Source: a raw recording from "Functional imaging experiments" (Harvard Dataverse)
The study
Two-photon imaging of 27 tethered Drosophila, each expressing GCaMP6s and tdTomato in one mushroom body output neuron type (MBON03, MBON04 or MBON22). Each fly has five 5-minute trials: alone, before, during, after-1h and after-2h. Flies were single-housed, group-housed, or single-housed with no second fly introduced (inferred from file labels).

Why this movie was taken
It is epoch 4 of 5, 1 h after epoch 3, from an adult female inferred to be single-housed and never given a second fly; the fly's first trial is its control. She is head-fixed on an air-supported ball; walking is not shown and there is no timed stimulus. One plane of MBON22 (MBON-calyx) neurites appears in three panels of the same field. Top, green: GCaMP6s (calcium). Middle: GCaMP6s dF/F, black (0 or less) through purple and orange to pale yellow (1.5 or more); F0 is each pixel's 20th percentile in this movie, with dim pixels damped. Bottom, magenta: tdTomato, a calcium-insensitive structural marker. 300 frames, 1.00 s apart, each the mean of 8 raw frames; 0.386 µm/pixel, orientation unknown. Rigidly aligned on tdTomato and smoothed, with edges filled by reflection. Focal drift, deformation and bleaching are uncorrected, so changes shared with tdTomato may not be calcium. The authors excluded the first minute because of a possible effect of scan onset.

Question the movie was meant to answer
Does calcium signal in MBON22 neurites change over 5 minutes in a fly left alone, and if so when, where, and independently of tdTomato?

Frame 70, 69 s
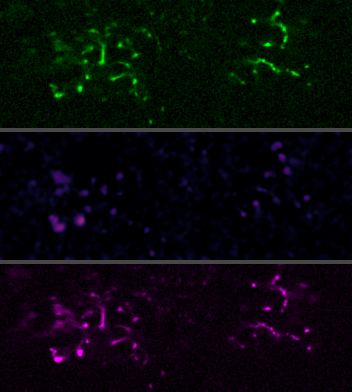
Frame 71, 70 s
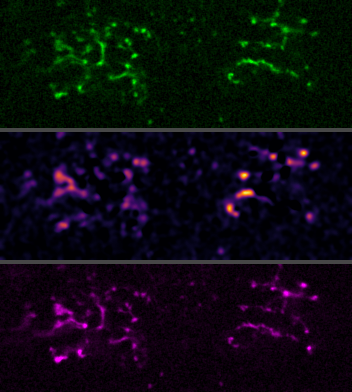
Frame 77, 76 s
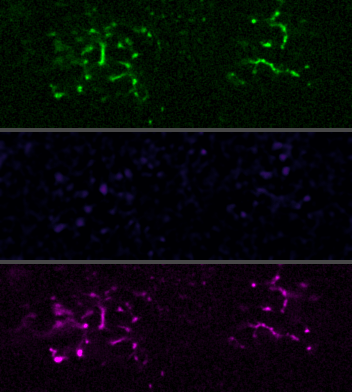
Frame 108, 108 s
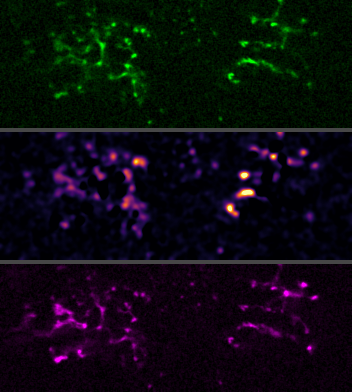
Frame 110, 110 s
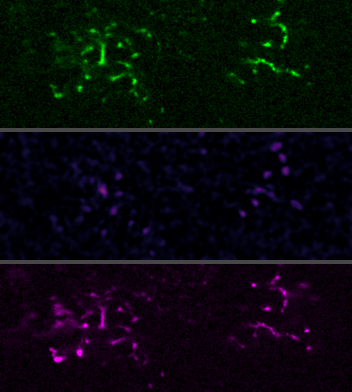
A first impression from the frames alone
Two interdigitated sets of MBON22 branches carry independent slow calcium signals. Seen: the second set rises and falls over tens of seconds while the first changes little. At 188 s the lower swellings are raised and the first set is low. From 206 to 231 s the lower swellings and forked neurites are low while first-set branches persist, and the lower swellings' tdTomato stays bright. My earlier analysis found almost no correlation between sets after the first minute, but r about 0.9 between the two groups within a set. Known: MBON22 terminals reach both sides of the brain (PMC4273437). Inference: the left and right MBON22 cells could share this plane with separate inputs, so averaging a whole field as one MBON22 signal would mix two cells. Compartments of one cell, or a second labelled cell type, are alternatives.

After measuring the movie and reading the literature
One labelled field contains two separately active neurite sets
In all five recordings of one fly, neurites labelled as a single neuron type fall into two sets that differ about four- to seven-fold in green-to-red colour and have largely separate calcium activity, so averaging the field may mix different neurons.

The decisive tests of cell identity, tracing and single-cell labelling, cannot be run on these files, and all five movies come from one fly. What follows is secure for this animal's recordings and open for MBON22 in general.

The first reader suspected that the branches belong to two sets with separate calcium signals. That holds. In this movie, after tdTomato correction, set B (lower swellings, forked neurites, outer swellings) moves together on the two sides (r 0.91-0.93), as does set A (0.89-0.91), while A and B are nearly uncorrelated (-0.04 to 0.25). B's green halves in frames 235-245 while its tdTomato stays at 0.95 and A's green at 0.94.

A second, separate property marks the same boundary: colour. Green-to-red ratio falls into two classes in 5 of 5 epochs, with only 10 of 308 ROI measurements near the dividing value, and 64 of 66 B and 224 of 242 A measurements correlate better with their own colour set. Median colour differs 3.6- to 7-fold. Frames in which the brain jumps in depth show two visibly different neurite sets.

Processing could have misled us. Focus, bleaching and alignment do create a false split in green alone, and display saturation touches 29 of 66 B measurements. The split survives removal of tdTomato components and restriction to unsaturated ROIs, although then only one or two right-side B ROIs remain, and none in epoch 3. Clustering on dynamics alone by an automatic cut failed. Frame averaging and smoothing would blur two sets together rather than create two colours (inference). Independence is incomplete: A and B correlate weakly (0.43, 0.37) in two of five epochs.

What the sets are is inferred. A single MBON-calyx projects to both sides, so the reader's left-and-right-cell idea is possible. A left-right pair should be mirror images, however, and B lies lateral to A on both sides (46 of 47 and 19 of 19 measurements). Two cells of one type should also have similar colour. I favour a second, co-labelled cell type. Aso 2014 (PMC4273437), the nearest paper opened, reports that extra cells in mushroom-body split-GAL4 lines depend on the reporter. New here is only the colour and activity split in this fly.

The consequence is practical: a mask over this whole field would mix two signals, and the more variable one may not be MBON22. The source paper was not found, so its masks may already separate them.

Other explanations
1. Left and right MBON22 cells (first reader's reading), about 20%. FOR: one cell per hemisphere, and a single MB-CP1/MBON-calyx projects to both crepines; each set spans both groups. AGAINST: B lateral on both sides (46/47 and 19/19), and the 4-7-fold colour step. A difference in resting calcium plus a tilted plane could rescue it. Test needed, not possible here: tracing or single-cell labelling.

2. Compartments of one MBON22 cell, about 15%. FOR: the sets touch at borders; weak A-B correlation in 2 of 5 epochs; reporters may traffic differently. AGAINST: sharp colour step in 5 of 5 epochs, and synchrony across the gap within a set but not across the border.

3. Focus, motion or bleaching, below 3%. FOR: strong focal jumps (tdTomato similarity down to 0.67), tdTomato decline, and a green-only split that does follow focus; some red is saturated. AGAINST: survives up to 8 tdTomato components and unsaturated ROIs; B's tdTomato trace, with mean and trend removed, does not follow its calcium trace (r -0.03 to 0.08).

4. Bleed-through or autofluorescence, below 2%. These would damp B's green, not make it fluctuate with steady red (inference).

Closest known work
Nearest, opened at passages: PMC4273437 (Aso 2014). Same: one MBON-calyx (MB-CP1) per hemisphere; a single cell's terminals reach the crepine on both sides; extra MBONs or off-target cells depend on reporter and insertion site. Differs: anatomy only, no calcium, and the passages read report no second set in an MBON22 line. Left as new: the colour and activity split in this fly's recordings.

PMC7909955 (opened at passages): lists MBON22 and its link to MBON24; no activity in the passages read.

PMC10945696, PMC11778931 and PMC4941532: opened with word searches for MBON22/calyx, MBON22/MBON-calyx/MB622B, and MB-CP1/MBON respectively; no match.

PMC12889419 (abstract opening only, not opened): larval left/right integration; different stage and question.

PMC10225628 (abstract opening only, not opened): larval calyx output neurons and odour intensity; not spontaneous activity in separate sets.

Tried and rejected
- Green-only clustering: three clusters, two of which trade brightness in both channels and follow focus.
- Automatic two-way average-linkage cut of residual traces: failed in 5 of 5 epochs, splitting off 1-3 noisy ROIs; replaced by colour class plus leave-one-out correlation.
- Sub-clusters inside A as left and right cells: nothing above the null, 5 of 5 epochs; A's signal is small, so this is weak evidence.
- Local bleed of B into A as the cause of the A-B correlation in epochs 1-2: a 2-5% slope persists at 40-90 px, so not only local bleed.
- Brain motion and B: r -0.34, -0.27, -0.39, -0.35, -0.02; only epoch 3 passes.
- ROIs near the midline and in the corner, and a few at the A-B border, are ambiguous.

